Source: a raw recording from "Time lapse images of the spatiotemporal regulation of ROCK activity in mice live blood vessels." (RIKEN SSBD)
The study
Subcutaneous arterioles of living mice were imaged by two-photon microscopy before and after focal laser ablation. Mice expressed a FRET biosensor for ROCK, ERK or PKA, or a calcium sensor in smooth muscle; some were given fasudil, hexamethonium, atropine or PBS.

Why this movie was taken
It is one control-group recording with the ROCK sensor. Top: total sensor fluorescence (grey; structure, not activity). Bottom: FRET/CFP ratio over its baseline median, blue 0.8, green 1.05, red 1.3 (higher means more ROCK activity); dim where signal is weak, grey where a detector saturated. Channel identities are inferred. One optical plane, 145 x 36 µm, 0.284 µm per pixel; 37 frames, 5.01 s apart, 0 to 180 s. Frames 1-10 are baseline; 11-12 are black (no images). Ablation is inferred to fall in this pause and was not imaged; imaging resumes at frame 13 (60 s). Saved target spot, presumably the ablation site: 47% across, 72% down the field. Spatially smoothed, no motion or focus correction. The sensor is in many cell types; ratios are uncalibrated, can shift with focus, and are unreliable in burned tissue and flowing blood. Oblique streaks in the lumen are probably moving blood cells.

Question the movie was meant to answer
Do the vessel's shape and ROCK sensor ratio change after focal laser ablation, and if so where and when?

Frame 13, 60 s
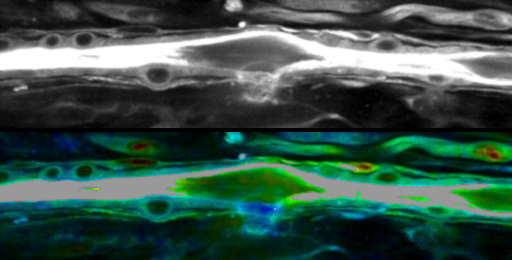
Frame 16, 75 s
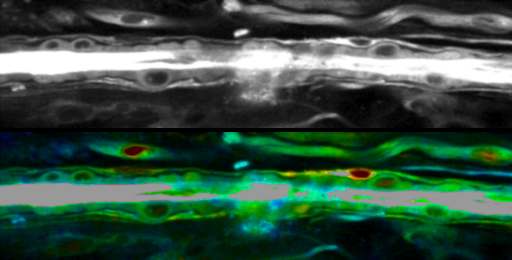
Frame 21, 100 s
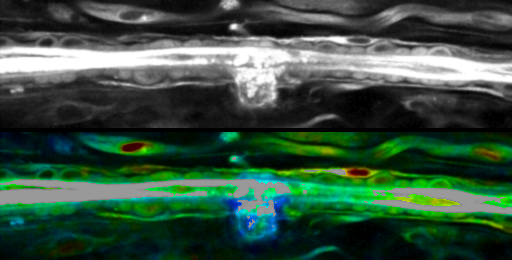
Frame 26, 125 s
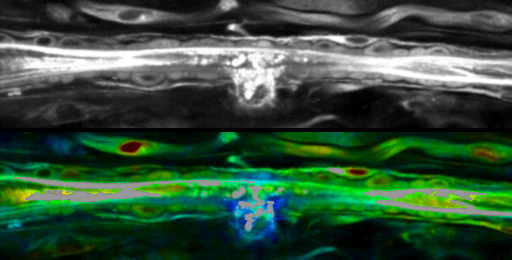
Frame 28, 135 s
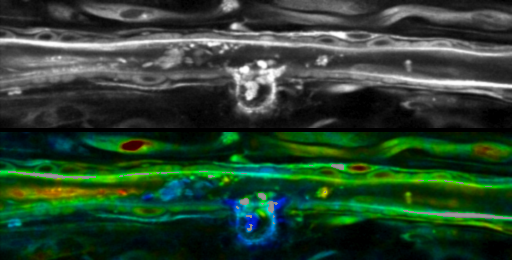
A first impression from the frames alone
A muscle-like bulge beside the plug appears in both clamps and reads high. Seen: during the first clamp (about 70-75 s) and again at 165-170 s, a grey lump fills the gap beside the plug, and a small patch there reads above its neighbours. At 165-170 s the lump is wedge-shaped and points outward. It is absent or much weaker while the lumen is open (135-155 s) and at 180 s. Inference: a contracting muscle cell at the wound edge may be squeezed through the gap, with a local ROCK rise that wall averages hide. Against this, the plug is blurred in the same frames, so a recurring focus shift could bring a different, high-reading cell into the plane.

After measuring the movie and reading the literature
Recurring bulge beside wound: probably changing image plane
A small, high-reading lump beside a laser wound in one mouse artery appears twice, and in all five frames that show it two large cells elsewhere in the wall are also clearly in view, so a change in which tissue lies in the image plane is the likelier cause than muscle squeezing through the wound, though this was not tested directly.

The test that would settle this, a z-stack with a muscle marker and separate CFP and FRET signals, cannot be run on this file, so the cause below is inferred.

After laser injury the arteriole clamps, partly reopens at about 135 s and narrows again from about 160 s. The first reader saw a lump with a raised ROCK ratio right of the burned plug in both clamps and suggested squeezed-out muscle with a local ROCK rise.

The lump is real, but it is one site in one movie: 5 of 25 post-injury frames. The ratio is 1.08-1.10 at frames 15-16 and 1.08-1.09 at 34-35, against 0.99-1.03 over 20-33, and grey level rises too. It is a dome the first time and a wedge the second. It is narrow: moving the measuring region 6 pixels right removes the second rise in 3 of 9 placements.

It follows the clamp imperfectly. It fades by about frames 18-21, while the lumen at the wound opens at 28, and is absent at 33 when the vessel is narrowing again. It follows the image plane better. In 5 of 5 patch frames two large nuclei elsewhere in the wall are clear; they are faint or differently cut through most of 19-32. The plug blurs at 34-35. Patch excess correlates with plug blur at 0.78 and with closure at 0.57; controlling each for the other leaves 0.68 and -0.25, and the later frames alone agree.

Several results go against this. Four of 9 frames with both nuclei clear lack the patch. Only one of two remote nuclei gains ratio at 34-35 (+0.072 against +0.067 for the patch; the other +0.002). In the first appearance neither matches the patch (+0.031 and -0.019 against +0.074). Two of five landmark regions do not follow the patch, and a perivascular spot looks different in the two appearances. Lumen closure and the lower nucleus are not separable in the first clamp. The plug was still forming early on, so its early blur is ambiguous.

I therefore hold a plane change at about 65%, with contraction-driven displacement without ROCK change as the main rival and a true local ROCK bulge at about 10-12%. The plane case is stronger for the second appearance than the first.

None of 4 other movies shows a recurring wedge, but none re-clamped. The nearest paper opened, PMC4196583, marks focus drift in vessel FRET traces and asks for antiparallel donor and acceptor changes. The source paper was not found. The finding is low value: seen in the pixels, probably an imaging-plane artefact.

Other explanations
1. Contraction thickens or displaces a cell at the wound edge, with no ROCK change (about 20%; overlaps the best explanation because clamp and plane are confounded). For: all 5 patch frames are in constricted periods; first appearance exceeds the remote sites. Against: absent at f21-27 and f33 despite narrowing; closure predicts little once blur is controlled. 
2. Contracting muscle squeezed through the gap with a true local ROCK rise (about 12%). For: wedge at f34-35; growth over f13-16 with landmarks already in view; gain of +0.074 not matched remotely in the first appearance. Against: wedge in 2 of 5 patch frames only; one-frame onset at f34; a remote nucleus gains as much then; no muscle marker. 
3. Optical bleed from saturated lumen or plug (about 2%). Against: both neighbours read lower. 
4. Noise (about 1%). Against: consecutive frames in both appearances; above the 99th percentile of sites at f34-35, but only the 96th at f15-16, where five listed sites, mostly in or by the plug, gained more.

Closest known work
Nearest opened: PMC4196583 (passages opened), FRET cGMP imaging in mouse vessels, including subcutaneous vessels. Same: vessel ratios with moving walls; it marks focus-drift artefacts and treats antiparallel CFP/YFP changes as the sign of a true FRET change. It also argues that ratioing should protect against tissue movement, which does not cover a different cell entering the plane. Differs: other sensor, no wound. PMC3543396 (passages opened): two-photon movement artefacts, including from vascular tone, filtered against reference frames. PMC4463726 (passages opened): intravital FRET pitfalls, no such bulge. PMC8445961 (abstract only): venous puncture plugs. Herniation searches gave nothing matching. Left as new: only this single example, no new biology shown.

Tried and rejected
Focus indices that failed or ran against the reading: small curved fibre (rho with excess 0.58, but spikes at f33), upper-right nucleus (-0.41), distant lower-right fibre (-0.48), lower-right tissue (0.06), tissue-strip registration (mixed). Bright-core width failed as a lumen measure because of saturation and debris. Grey-level closure indices at three sites near or right of the wound agree (0.52-0.54 here), one to the left does not (0.11); all are crude. The landmark nuclei were chosen by eye in the same movie, not blind. Processing: smoothing, gamma 0.7 and an uncorrected single section could not by themselves make a patch for two consecutive frames, but an uncorrected single section is exactly what could produce the proposed plane artefact; saturated pixels were excluded from ratios.

